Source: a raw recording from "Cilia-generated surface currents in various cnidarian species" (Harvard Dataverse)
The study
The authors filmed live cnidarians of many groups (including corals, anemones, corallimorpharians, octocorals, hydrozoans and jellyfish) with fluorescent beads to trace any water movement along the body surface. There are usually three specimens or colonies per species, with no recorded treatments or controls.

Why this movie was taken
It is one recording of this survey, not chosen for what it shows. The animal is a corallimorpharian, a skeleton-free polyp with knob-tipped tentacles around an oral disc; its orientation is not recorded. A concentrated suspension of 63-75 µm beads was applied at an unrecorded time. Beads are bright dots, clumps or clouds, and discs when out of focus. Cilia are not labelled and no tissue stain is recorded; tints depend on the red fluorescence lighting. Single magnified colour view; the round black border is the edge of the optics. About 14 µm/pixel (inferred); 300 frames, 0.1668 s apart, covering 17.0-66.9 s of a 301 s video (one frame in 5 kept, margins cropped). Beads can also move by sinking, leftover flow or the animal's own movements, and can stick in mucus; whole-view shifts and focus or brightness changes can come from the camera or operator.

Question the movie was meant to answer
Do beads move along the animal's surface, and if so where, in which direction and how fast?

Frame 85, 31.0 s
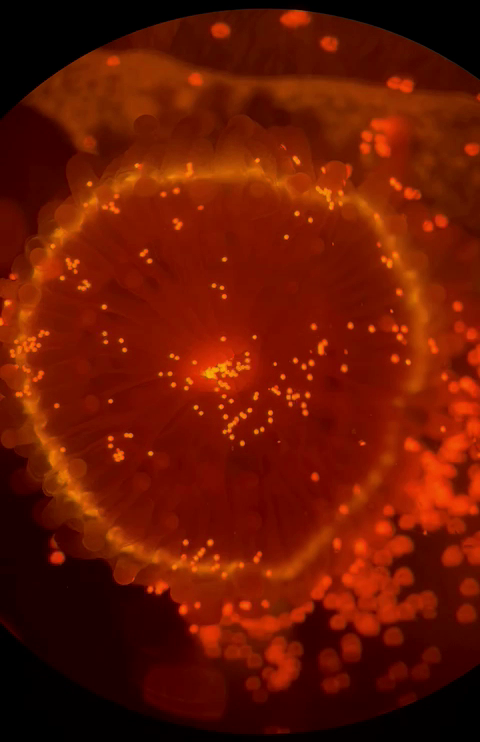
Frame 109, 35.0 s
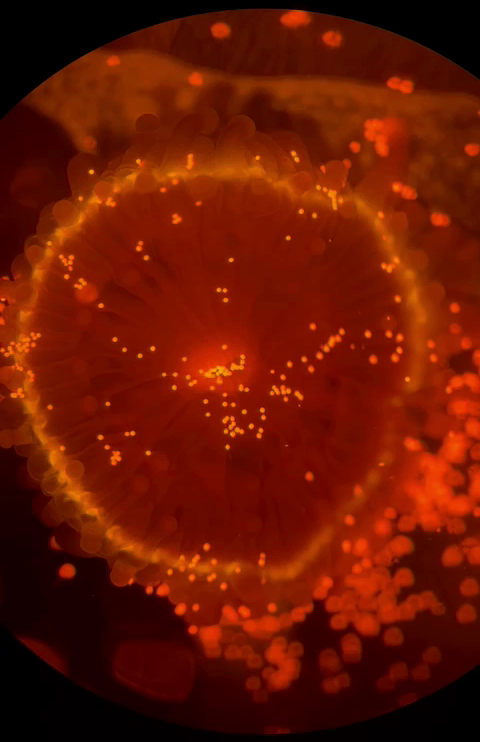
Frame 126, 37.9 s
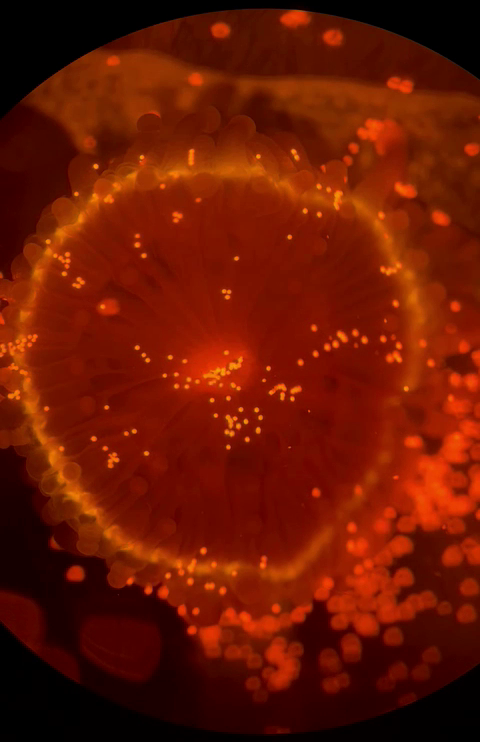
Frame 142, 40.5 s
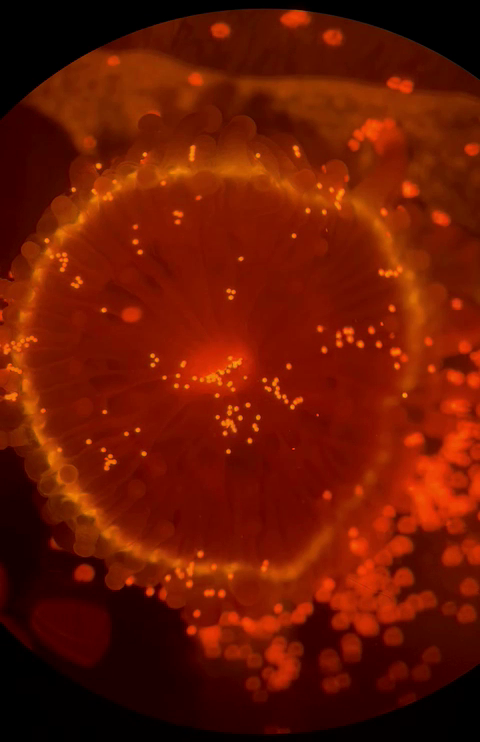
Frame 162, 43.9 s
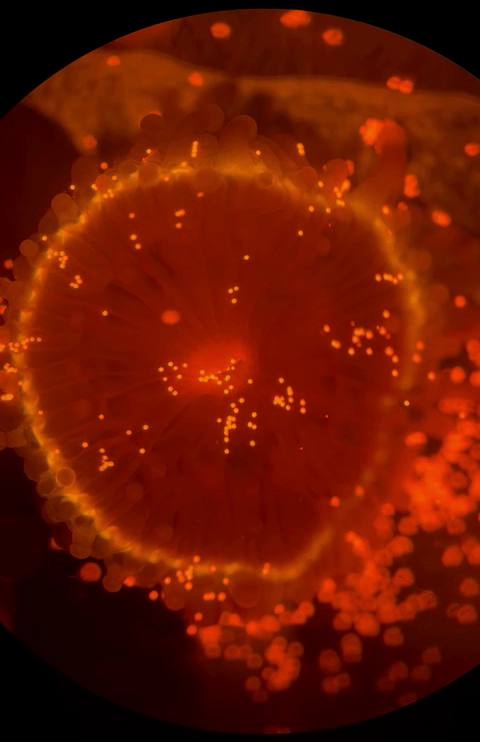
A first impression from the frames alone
Marginward bead creep in one outer sector matches the movement of the polyp's own knobs and spots, so part of it may be tissue displacement rather than surface transport. Seen: from about 31 to 48 s the bead cluster shifts roughly 0.25-0.3 mm toward the margin. By eye on the close-ups, at least two faint round spots over the disc and a ring-outlined tentacle knob shift by about the same amount in nearly the same direction, while the bright band stays put. From about 48 s the knob is nearly still, and the cluster and spots drift at most about 0.1 mm more. Earlier (18-26 s) the knob moved slightly inward, so it can reverse. Known: Corynactis carries knobbed tentacles in radial rows, so the spots could be defocused inner knobs. Inference: inner tentacles leaning outward, or the disc surface sliding or stretching inside a fixed margin, could carry resting beads. My notes treated the polyp as nearly still, so cilia, mucus or current may have been credited with too much of the slow outer creep. The fast convergence near the mouth is not explained this way.

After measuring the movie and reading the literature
Beads and tentacle tips drift outward over still disc
On one coral-like polyp a small group of beads crept toward the rim while the tips of nearby inner tentacles leaned the same way over a similar distance, but most of the measurable disc surface beneath moved far less, so stretching of the disc is unlikely to explain most of the creep.

What moves this bead group was not shown. Cilia, mucus and depth are invisible here, and a test of the disc right beside the group came out mixed. What can be judged is whether the animal's visible parts move as the first reader said.

They do. The substrate is steady. From 31 to 48 s, 3 of 3 tracked members of the group creep 14-21 px toward the rim, about 0.19-0.29 mm at the inferred scale. In the left half, 7 of 7 tracked round spots move outward 8-18 px. In the right half 3 of 4 do, with weaker tracking. The outlined knob could only be followed by eye; it moves a similar distance and then nearly stops. The spots look like the heads of inner tentacles, and the inner crown seems to be spreading (inference; a change in height could mimic a lean in this single projection).

Most of the visible disc does not follow. With beads and knobs masked, 29 of 32 overlapping patches that fix the radial direction stay within -3 to +5 px, median +2.6, and artificial shifts were recovered in 74 of 74 patches. Kymographs agree. Against this, 4 of 20 patches around the group and its nearest knobs move +7 to +12 px. Some of that is probably knob edges leaking into the patches, since widening the mask removed most such values, but not all. Disc carriage is therefore unlikely as the main cause, at about 12%, and not excluded locally.

Beads in the sector do not move as one sheet. Seven of nine go outward, by 11-33 px, one hardly moves and one goes 30 px inward. One member later leaves the group and returns inward while the group stays. Over the whole disc 18 of 37 beads go outward and 13 inward. Timing does not prove coupling to the tentacles: a bead that ends up inward correlates with the knobs as well as the group does. No knob lies concentrically beneath the group; contact with a tentacle stalk is untested.

Neither other specimen showed knobs and beads shifting outward together, though few beads could be followed in one.

The nearest paper opened, PMC13111671, uses this dataset, groups this species as mainly mouthward, and describes inward and outward bead domains generally; the passages read do not compare beads with tentacles. What is new is small: in one specimen inner tentacles lean by about as much as slow beads creep, so slow tracks need a tentacle check, while the disc correction looks small.

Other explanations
Carrier of the bead group (shares sum to 100%): 
1. Slow ciliary or mucus transport that coincides with tentacle spreading, about 40%. For: beads slip past each other at different speeds. Against: no direct view of cilia or mucus. 
2. A tentacle stalk or knob pushes or holds the group, about 28%. For: similar distance and the group mostly keeps together. Against: no concentric knob beneath it; one member leaves. An off-centre contact is untested. 
3. One outward water or mucus motion moves both beads and tentacles, about 17%. Not testable here. 
4. Disc tissue carries the beads, about 12%. For: 4 of 20 nearby patches at +7 to +12 px and the shared slow course. Against: 29 of 32 specific patches near zero, and unequal bead speeds. A thin surface layer without texture could move unseen. 
5. Camera drift, whole-polyp translation or tilt, about 3%. Against: static substrate and spots outward on both sides. Two-dimensional projection cannot tell a lean from a height change of the knobs. 
Timing is not diagnostic: the group correlates 0.77 with mean knob increments, yet a bead that ends up inward gives 0.87.

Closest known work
PMC13111671 (opened, passages only): same dataset and species; beads moving toward or away from the mouth on oral discs are already described there. What is left here is the measured outward lean of inner knobs beside outward-creeping beads in one specimen, and the small disc shift. 
PMC13319206 (not opened, search opening only): ciliary flow in black corals by video and micro-PIV; different animals. 
PMC12377810 (not opened, search opening only): tentacle pulsation drives flow in pulsating corals; rhythmic pulsing, not slow spreading.

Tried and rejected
Disc as main carrier: made unlikely, not excluded. The rerun in a check weakened the first, cleaner result of a check by exposing nearby patches at +7 to +12 px. The wide grid in a check already held such patches at (130,460), (130-150,480) and (150-170,500), plus implausible jumps near the rim; the first draft did not report the former. 
Camera drift: rejected. Time correlation as evidence of coupling: rejected. Knob concentrically under the group: not found. Correlation tracking of knobs replaced by edge-circle tracking; K1 and K9 failed and were not used. 
Shared reversal near frame 60: mixed; some beads and K2, K3 turn at frames 59-72, but K4 to K8 turn at 8-52 and several beads do not turn. 
Excerpt and averaging: motion is under about 0.4 px per kept frame, so keeping one frame in five cannot alias it; medians over a few frames (about 1 s) cannot create a 17 s drift. Compression blocks and single-plane projection limit the texture test. Only 50 s of 301 s was examined.

